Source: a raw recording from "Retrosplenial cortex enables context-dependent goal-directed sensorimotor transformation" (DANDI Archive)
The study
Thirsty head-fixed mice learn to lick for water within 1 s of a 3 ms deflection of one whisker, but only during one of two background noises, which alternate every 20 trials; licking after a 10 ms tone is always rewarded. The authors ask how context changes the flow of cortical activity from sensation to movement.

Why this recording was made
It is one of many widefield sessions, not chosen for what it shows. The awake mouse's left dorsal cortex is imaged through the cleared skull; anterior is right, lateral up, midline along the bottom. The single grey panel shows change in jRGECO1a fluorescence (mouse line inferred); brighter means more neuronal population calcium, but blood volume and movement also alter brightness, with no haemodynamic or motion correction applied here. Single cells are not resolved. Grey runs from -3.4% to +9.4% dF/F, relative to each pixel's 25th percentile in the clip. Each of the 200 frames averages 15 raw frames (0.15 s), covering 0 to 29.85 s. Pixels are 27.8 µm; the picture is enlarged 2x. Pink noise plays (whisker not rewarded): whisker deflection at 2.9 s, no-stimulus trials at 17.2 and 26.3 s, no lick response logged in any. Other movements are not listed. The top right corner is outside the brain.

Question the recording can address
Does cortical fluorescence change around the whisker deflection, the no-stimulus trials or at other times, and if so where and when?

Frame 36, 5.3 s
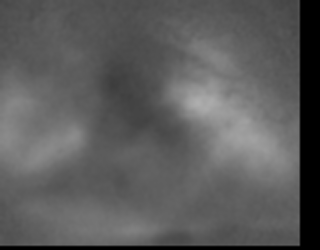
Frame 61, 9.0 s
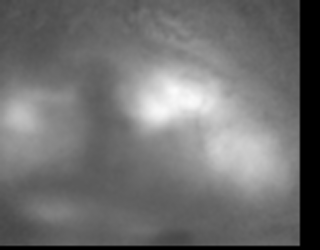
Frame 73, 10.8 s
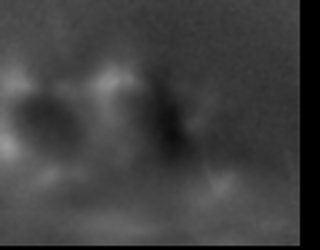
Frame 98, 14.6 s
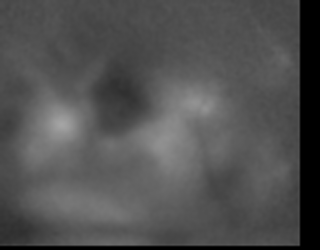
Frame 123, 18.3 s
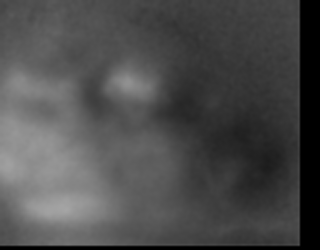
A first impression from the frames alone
A column-sized focus keeps returning at the stimulated whisker's position without a deflection. Seen: a very small focus appears at the same place at 3.3 s (after the deflection), then at 17.0, 20.0-20.6, 24.6 and 28.9 s with no deflection. It stays compact and stationary and can persist about 0.6 s while neighbouring somatosensory cortex is a trough. The notes treat these appearances mostly singly; the shared position is the point. Inference: the trained whisker's column may be preferentially reactivated or held active, or that whisker may get extra self-generated input, for example if it carries a stimulator particle or is the longest whisker left. A local patch of high indicator expression or less vessel cover is a duller explanation.

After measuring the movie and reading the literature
Trained whisker's cortical spot lights up unprompted
In one awake mouse, trimmed by the study's protocol to a single whisker, the quarter-millimetre patch of touch cortex that responded to one flick of that whisker also lit up 13 times in 30 seconds with no flick delivered, though whether the mouse was moving the whisker is unknown.

Untested first: there is no whisker video, no pre-training or intact-whisker session and no raw fluorescence here, so cause is not established.

What is seen is firm for one mouse. A tiny bright spot keeps returning at one pixel of barrel cortex, about 200-250 µm across, the size of a barrel column. The clip's single deflection produces its strongest new small-scale response in the searched whisker region at that pixel. The spot then appears in 13 undriven bouts in 30 s, up to 0.75 s long; at 16.8 s its surround is almost silent.

The same pixel recurs in the other session opened from this mouse, though deflections there stand out only weakly. Among three other calcium mice, one shows foci at its own evoked site, one is borderline and one does not; the tdTomato control has none near the site. Motion does not explain it. Local indicator gain is not excluded: rings of surrounding cortex predict much of the contrast, although that test is contaminated by the spot's own edge, and 12 of the 30 highest-surround frames lack the focus. Frame averaging and excerpting cannot make a fixed spot, but they hide the order of events and the typical rate.

The reader's interpretation is partly supported. The column leads whisker cortex in isolated foci, but by a plain threshold four other sites are active in more frames, and an orofacial site is stronger. The Methods offer a simple reason for a favoured column: all whiskers but C2 were trimmed, and C2 carries a metal particle. Only that column has a long whisker to report self-motion or contact. Under the same trimming, C2-column neurons depolarise at whisking onset. Reactivation by training is untested.

One detail is suggestive. The deflection also lit a whisker S2 focus (0.44); in all 13 undriven bouts S2 was lower, and in 11 its ratio to S1 was below 0.25. But this compares many events with one deflection, bouts were chosen on S1, S1 and S2 foci still correlate (r=0.38), the second session agrees only weakly (4 of 7), and in another mouse both larger bouts did include S2. I claim this only for the main clip.

Nearest opened paper: PMC7026117, spontaneous events matching C2-evoked templates. What remains new is a small calcium example at column scale. No passage or caption seen in the source reports it. Best account, about 0.65: ordinary reafferent or ongoing activity of the only spared whisker's column.

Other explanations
1. Centrally generated activity confined to the trained or spared column (bias or reactivation), about 0.15. For: S2 partner weak in 13 of 13 main-clip bouts; focus in a trough at 16.8 s. Against: 1 evoked trial in this clip; S2-selected events show S1 of 0.3 or more in 3 of 7, and S1 and S2 foci are positively correlated when undriven (r=0.38 main, 0.41 second session, 0.55 PB178); training is confounded with sparing.
2. Local optical or expression gain scaling wide activity, about 0.12. For: fixed place; spot follows its ring with slope 1.22; five surround rings together predict 86% of spot-contrast variance, although the inner ring overlaps the focus's own tail, so that test is not decisive. Against: contrast against ring r=0.37, global r=0.15; inner ring alone 20%; 12 of 30 highest-ring frames lack the focus and 8 of 100 low-ring frames have it; the site gains contrast newly at the deflection.
3. Movement or haemodynamic artefact, about 0.08. For: neither was corrected. Against: vessel-pattern amplitude 1.03 in focus frames against 1.12 elsewhere, r=-0.13; no focus near the site in 1 tdTomato movie, which has no matched behaviour.
4. Selective viewing: partly true by plain threshold, but not for isolated foci within whisker S1.

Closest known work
PMC7026117 (opened by passages), nearest: voltage-dye imaging, C2-evoked templates matched to spontaneous activity, whisker motifs counted, including quiet wakefulness. Same: spontaneous events resembling the C2-evoked response. Differs: whole-hemisphere templates, much of it under anaesthesia, no column-restricted focus or S1 without S2 in the passages read. Left as new: only a calcium example, in a task mouse with one whisker, of a column-sized undriven focus with a weak S2 partner.
PMC10263341 (opened): same C2-only trimming; C2-column excitatory, PV and VIP neurons depolarise at whisking onset without touch. Differs: intracellular, no map.
PMC8285666 (opened): wide-field C2 detection task, same trimming; passages found do not treat spontaneous foci.
PMC6972923 and PMC8632658 (abstracts only): evoked S1/S2 responses; spontaneous and evoked barrel-cortex activity at cellular scale.

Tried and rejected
Static gain as the whole story: not favoured, not excluded. Motion: vessel pattern not raised in focus frames. Full replay of the evoked pattern: S2 below the evoked level in 13 of 13 main-clip bouts; does not generalise to PB178. Uniqueness by raw threshold: failed. Consistent distant partner: partial weights RSC 1.33, wM1/2 0.62, wS2 -0.33, no significance test, autocorrelated data, not used. An earlier ratio analysis mixed driven and undriven bouts; a check separates them. Averaging: each frame averages 0.15 s with 0.8 px smoothing, which cannot create a fixed focus but hides onset order, merges brief S1 and S2 events, slightly widens the spot, and prevents separating a fast reafferent burst from sustained activity. The per-pixel 25th-percentile subtraction shifts each pixel's zero, so absolute contrast at the spot is relative, though its changes in time are not. The clip is a 30 s excerpt near the end of the session, so rates need not be typical. First script crashed on an import.

